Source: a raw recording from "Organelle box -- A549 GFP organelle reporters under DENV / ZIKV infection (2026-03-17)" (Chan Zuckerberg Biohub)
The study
Live A549 human lung adenocarcinoma cells, each well carrying one GFP-tagged organelle marker, were imaged in 3D every 6 h on a spinning-disk confocal, uninfected or after adding dengue or Zika virus.

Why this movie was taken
It is one field of a collection comparing organelle markers with and without virus; nobody chose it for what it shows. This field is from dengue well C4; the same marker was filmed in 9 dengue fields (C4) and 17 uninfected fields (A4, B4). Left: GFP-tagged SLC3A2, marking the plasma membrane, as a maximum projection that may not span the cells' whole depth, shown at gamma 0.7 with fixed contrast; the brightest parts can saturate. Right: label-free phase, one plane. No channel reports which cells are infected. There are 5 frames, at 0, 6, 12, 18 and 24 h after the first; filming began a few hours after virus was added, exact delay and dose not given. Scale 0.353 µm per pixel. Cells can move, divide or detach unseen between frames. Bleaching, drift and focus are uncorrected. Fields of one well may overlap and are not independent replicates.

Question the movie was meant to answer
Do the plasma-membrane marker, cell shape or cell number change over 24 h in a dengue-virus well, and does any change differ from uninfected wells?

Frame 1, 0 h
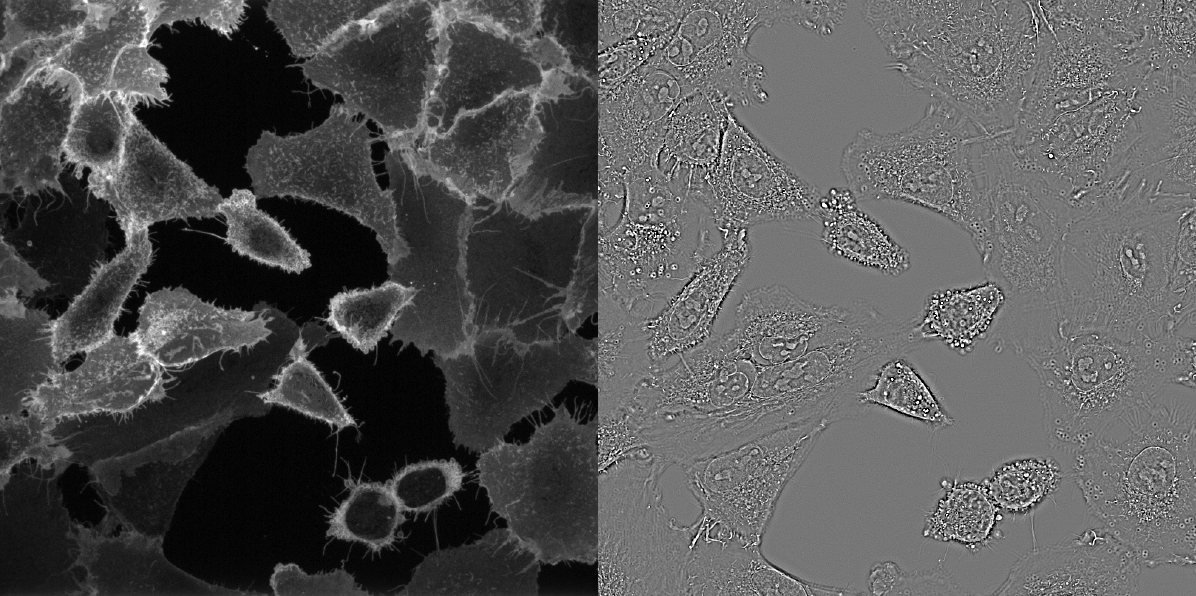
These A549 lung epithelial cells carry GFP-tagged SLC3A2 (CD98 heavy chain), a membrane glycoprotein that, from other work, escorts amino-acid transporters such as LAT1 to the cell surface and supports β1-integrin signalling. Dengue virus enters by endocytosis and replicates on ER membranes, so any change at the plasma membrane would probably be indirect, through altered trafficking, adhesion, stress or death. The movie asks whether surface marker, shape or cell number shifts over the next day.

At this point the cells form a subconfluent epithelium with open substrate still to fill. SLC3A2 outlines cell borders, short surface projections that are probably microvilli, and the filopodia or retraction fibres fringing free edges. Signal rises where neighbours meet, as expected where two membranes stack or fold. Levels differ widely: broad, flat cells are dim, while compact ones are bright, probably from both unequal expression and more membrane per projected area in thicker cells.

Most cells are well spread, with clear nuclei and nucleoli in phase. A few are compact and granular; two touching rounded cells may be recent daughters, and one spindle-shaped cell bears a cluster of blebs at one end. Such shapes also fit migration, weak adhesion or stress, so none identifies infection.

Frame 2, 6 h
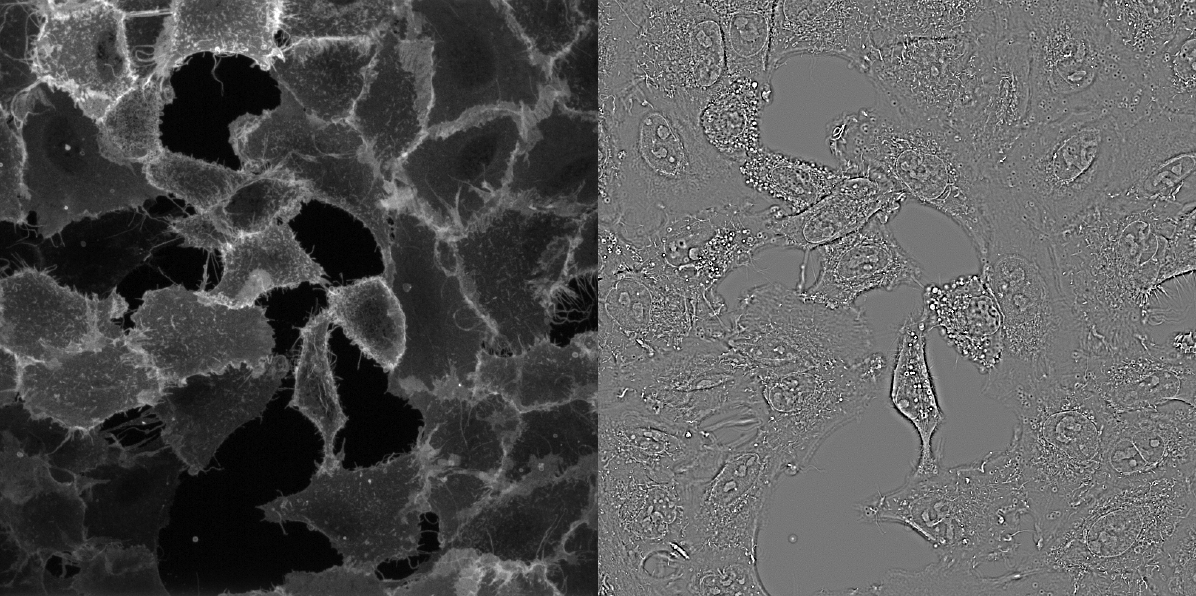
The cells are spreading and migrating into the open substrate, so the epithelium is more continuous after 6 h: bare substrate has fallen from about 17% of the field to about 8%. In the centre, where compact cells stood apart, a chain of touching cells now bridges the main gap. The blebbing spindle cell and the touching rounded pair are no longer recognisable in their earlier shapes. A flat cell now lies near the pair's former site, so respreading is plausible, but 6 h is too long to match identities or to count divisions.

Arp2/3-driven actin protrusion probably powers this advance. One cell bordering the upper gap carries a folded, SLC3A2-rich edge resembling a ruffle, and long thin fibres cross a gap on the left, probably retraction fibres left by moving cells. SLC3A2 remains at surfaces and contacts, with no obvious internal build-up. The more even brightness fits compact cells flattening, without requiring lower expression.

Several cells remain compact and granular. Two belong to the bridging chain, and a third touches a stretched, spindle-shaped cell at the edge of the lower gap. They are attached and their neighbours are well spread, so widespread rounding or loss is absent. This is ordinary A549 behaviour, with no evident dengue effect so far.

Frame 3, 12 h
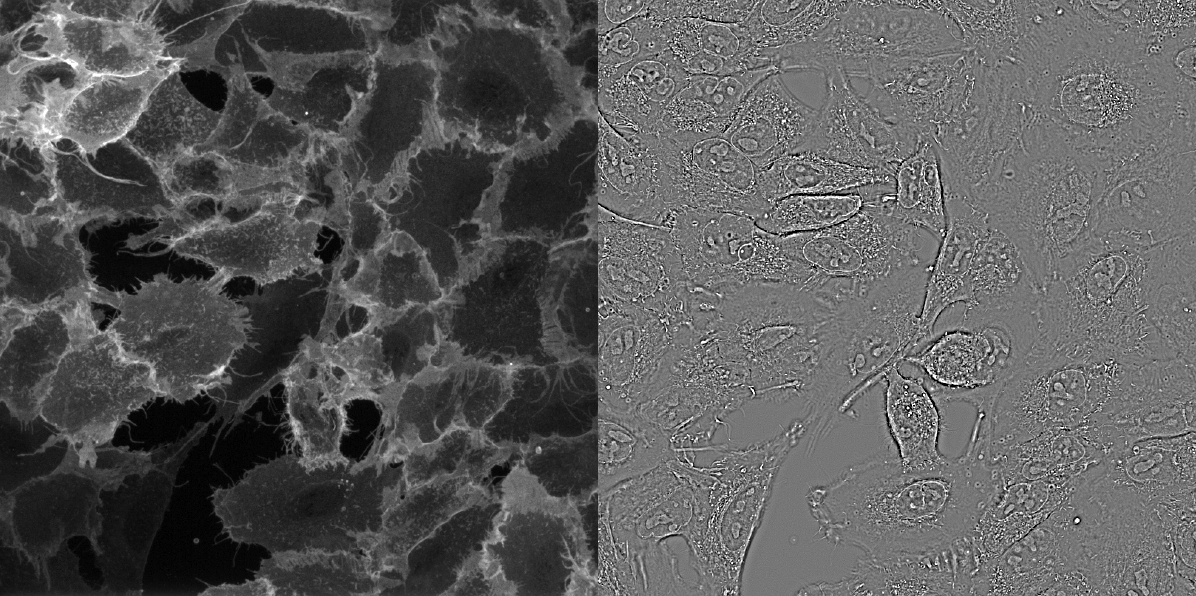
The epithelium is still closing its gaps: the upper opening has shrunk to small slits, the central one is largely covered, and only about 2-3% of the field is still bare, mainly in the lower gap. Part of the central cover is a broad, SLC3A2-poor cell that reaches out beside the spiky-edged cell on the left. An SLC3A2-poor cell already lay along that border at 6 h, so this is probably the same cell moving forward, its nucleus now near the old gap edge and its thin front over former substrate. Another dark area above the spiky-edged cell is not a hole: phase shows a nucleus, a vacuole and granules there, so that cell carries almost no tagged protein. Low signal therefore can mean low expression, thin membrane or both, and dark areas in the marker channel are not always empty.

Migration probably continues through front protrusion and rear detachment. Long SLC3A2-positive tails trail from several cells, consistent with rears whose integrin adhesions release slowly. Near the centre, two compact cells persist and ruffled, folded membrane surrounds them; crowding, division or stress could each explain this.

SLC3A2 remains mostly at surfaces and contacts. A small group of bright spots beside the nucleus of one flat cell at the lower gap may be endosomes, but no large internal pool is evident. Filling could reflect spreading, immigration or division, and nothing here points specifically to dengue.

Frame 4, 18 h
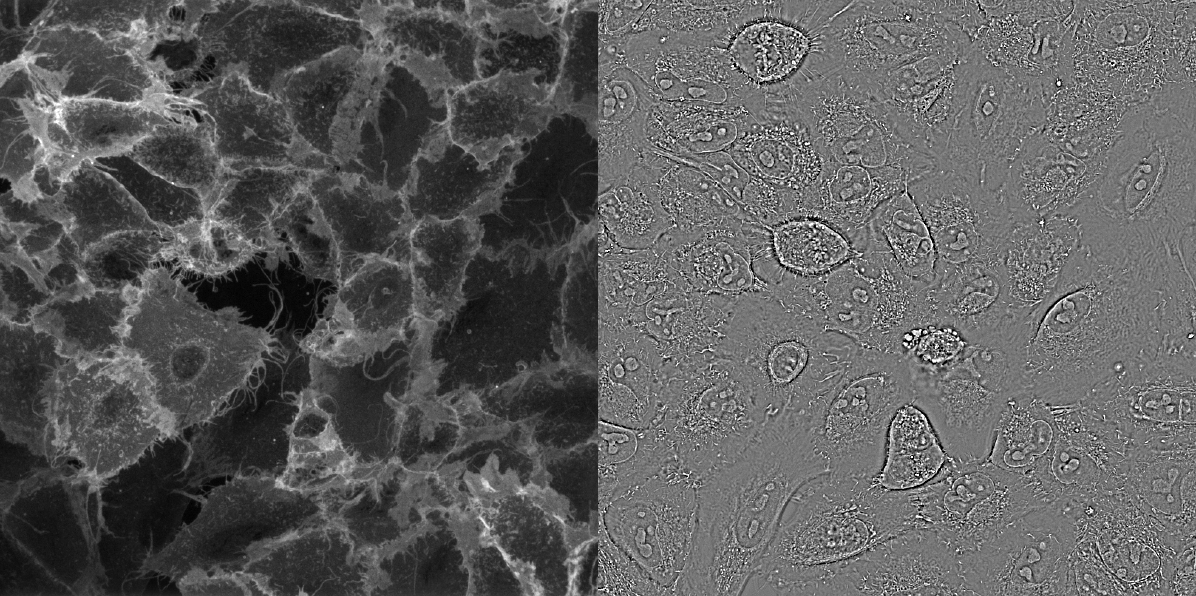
The epithelium is now close to confluent. Broad, SLC3A2-poor cells have spread over most of the lower gap, where phase shows nuclei and cytoplasm on formerly bare substrate. A central area still lacks marker, but phase shows a nucleated, granular cell there, so that cell makes little or no tagged protein.

The spiky-edged cell has become angular, and its free side has moved forward by several micrometres since 12 h. Long, curling SLC3A2-positive fibres now run from that side across the SLC3A2-poor neighbour. Since the edge has made a net advance, they are not simply what a retreating margin left behind. They could be long filopodia, tethers pulled from the contact with that neighbour, or the broken remains of tails seen there at 12 h. A rimmed dark oval over its nucleus may mean the projection misses the membrane arching above, rather than a loss of SLC3A2.

Several compact or rounded cells now stand out. Two in the upper half are rounded and fringed by short radial fibres, the anchoring seen when cells round up for mitosis, though detachment or stress would also fit and no chromosome plate is clear. One, near the centre, is shrunken with blebs, which fits early death. Most neighbours stay flat with surface SLC3A2, and rounded and blebbing cells also occur in uninfected wells, so a dengue effect is not established.

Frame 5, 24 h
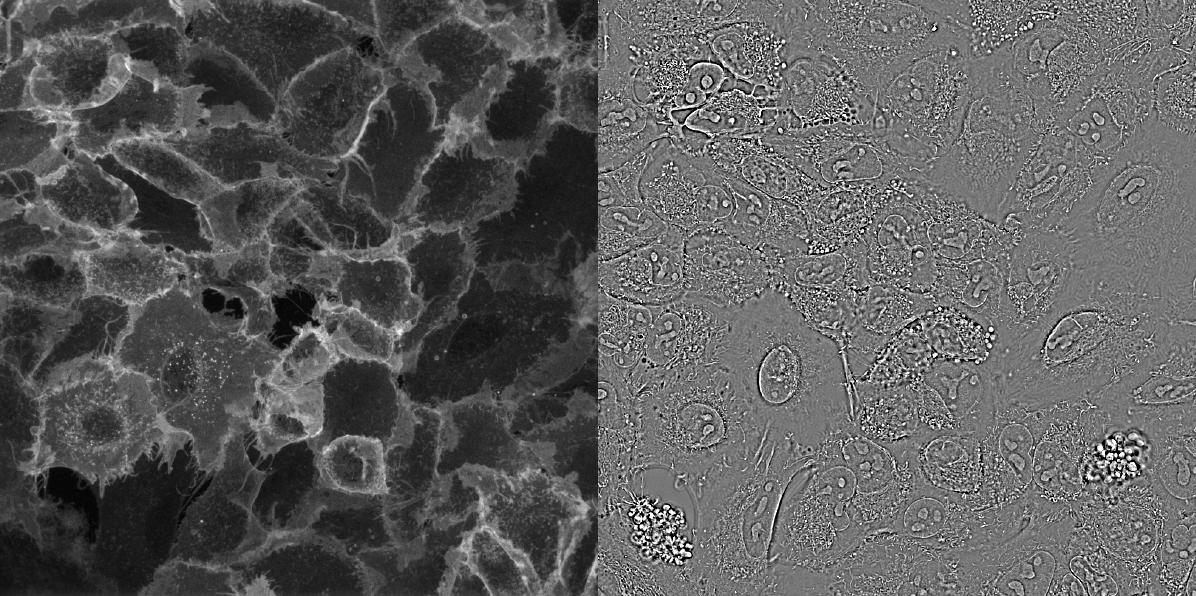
Most of the epithelium stays spread and nearly confluent, but two tight clusters of coarse vesicles, each about 25 µm across and resembling apoptotic remnants, have appeared low on the left and low on the right. The left one sits where a flat, nucleated, SLC3A2-poor cell lay at 18 h, with bare substrate now beside it, so that cell has probably died or pulled away. The right one lies over flat cells whose SLC3A2 layer is unbroken, so it may be a corpse that settled from elsewhere.

The two rounded cells of the upper half are no longer rounded, and flat nucleated cells occupy their areas, fitting either division or respreading. The lower compact cell's site still holds a thick, granular, SLC3A2-rich cell, now one of a curved group of such cells in the centre. The blebbed cell's fate is unclear, since this group also covers its area. Cytoplasm elsewhere looks coarser than at 18 h, from stress, crowding or a small focus change.

The angular cell has broadened and lost most of its curling fibres, and SLC3A2 now forms dozens of round puncta beside its nucleus, about five times as many as at 18 h. Its left neighbour is speckled too, but already was. The new puncta are probably endosomes or lysosomes: in other cells, the LAT1-SLC3A2 complex can be endocytosed and sent to lysosomes (PMC12669767). A shifted focal range could also reveal them. Surface SLC3A2 persists. Blebbing, vesiculated cells also occur in uninfected wells, so without infection status neither death nor puncta can be assigned to dengue.

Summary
A549 cells carry SLC3A2 at their surface, where, from other work, it chaperones amino-acid transporters and supports integrin signalling. Over 24 h these cells spread and migrated from a gapped sheet into a nearly confluent one. At 0 h, flat cells bordered open substrate, about 17% of the field, on which compact cells stood apart. By 6 h touching cells bridged the central gap and about 8% was bare. By 12 h thin SLC3A2-poor cells had spread into it, leaving 2-3%, and by 18 h they covered most of the lower gap too. Actin-driven protrusion and integrin adhesion probably powered this, while long tails suggest rears withdrawing from lasting attachments. SLC3A2 stayed at surfaces and contacts throughout, although at least one nucleated cell showed almost none. At 18 h several cells were rounded, and one was shrunken and blebbed. By 24 h two vesiculated clusters had appeared, probably dead cells, with bare substrate beside one, and one angular cell had gained many perinuclear SLC3A2 puncta. Most cells remained spread and attached.

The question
The movie answers the question partly. Cell shape changed: compact and isolated cells gave way to a flatter, fuller sheet from 0 to 18 h. Cell number rose: by eye, just under 30 nuclei could be marked at 0 h and just over 50 at 24 h, although division cannot be separated from immigration. Two probable deaths at 24 h are the main loss. Over covered ground, mean SLC3A2 signal changed little (about 8% higher at 24 h than at 0 h), and flattening, depth coverage and bleaching prevent reading it as expression.

Four uninfected fields filled in the same way, so spreading and gap closure are not dengue effects. They also contained rounded, blebbing and vesiculated cells, so death alone does not mark infection. Two differences are only leads. From 18 to 24 h the mean signal over covered ground fell by about 4% here and 10% in a second field of this dengue well, while it rose by 2-15% in the four uninfected fields. Phase texture also became about twice as coarse in both dengue fields, but it did so in one uninfected field too. With one dengue well, no infection marker and uncorrected focus, a dengue effect is not established.

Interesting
1. One angular cell had about five times as many round SLC3A2 puncta beside its nucleus at 24 h as at 18 h; its left neighbour was speckled at both times. They could be endosomes or lysosomes, since in other cells the LAT1-SLC3A2 complex can be endocytosed and degraded in lysosomes (PMC12669767). Among the six fields compared, this was the densest such group at 24 h, but it is one cell, and any viral link is uncertain. Test with full-depth stacks, EEA1, Rab11 and LAMP1 staining, dengue NS3 or dsRNA staining, and matched controls.

2. SLC3A2 levels differ strongly between neighbours, and dim or unmarked cells cover much of the closing gaps. Low expression could accompany greater spreading, or thin membrane could simply look dim. The difference is clear; the cause is not. Test with antibody against total SLC3A2, a uniform membrane dye, and tracking of sorted high and low expressers.

3. Two vesiculated clusters appear at 24 h. The left one replaces a flat nucleated cell and adjoins bare substrate; the right one lies over an unbroken sheet and may have settled there. They could be apoptotic cells, virus-induced or from ordinary turnover, since similar cells occur without virus. Death is likely, its route unknown. Test with imaging every 10 min, caspase-3/7 and membrane-integrity dyes, viral antigen, and death counts across infected and uninfected wells.

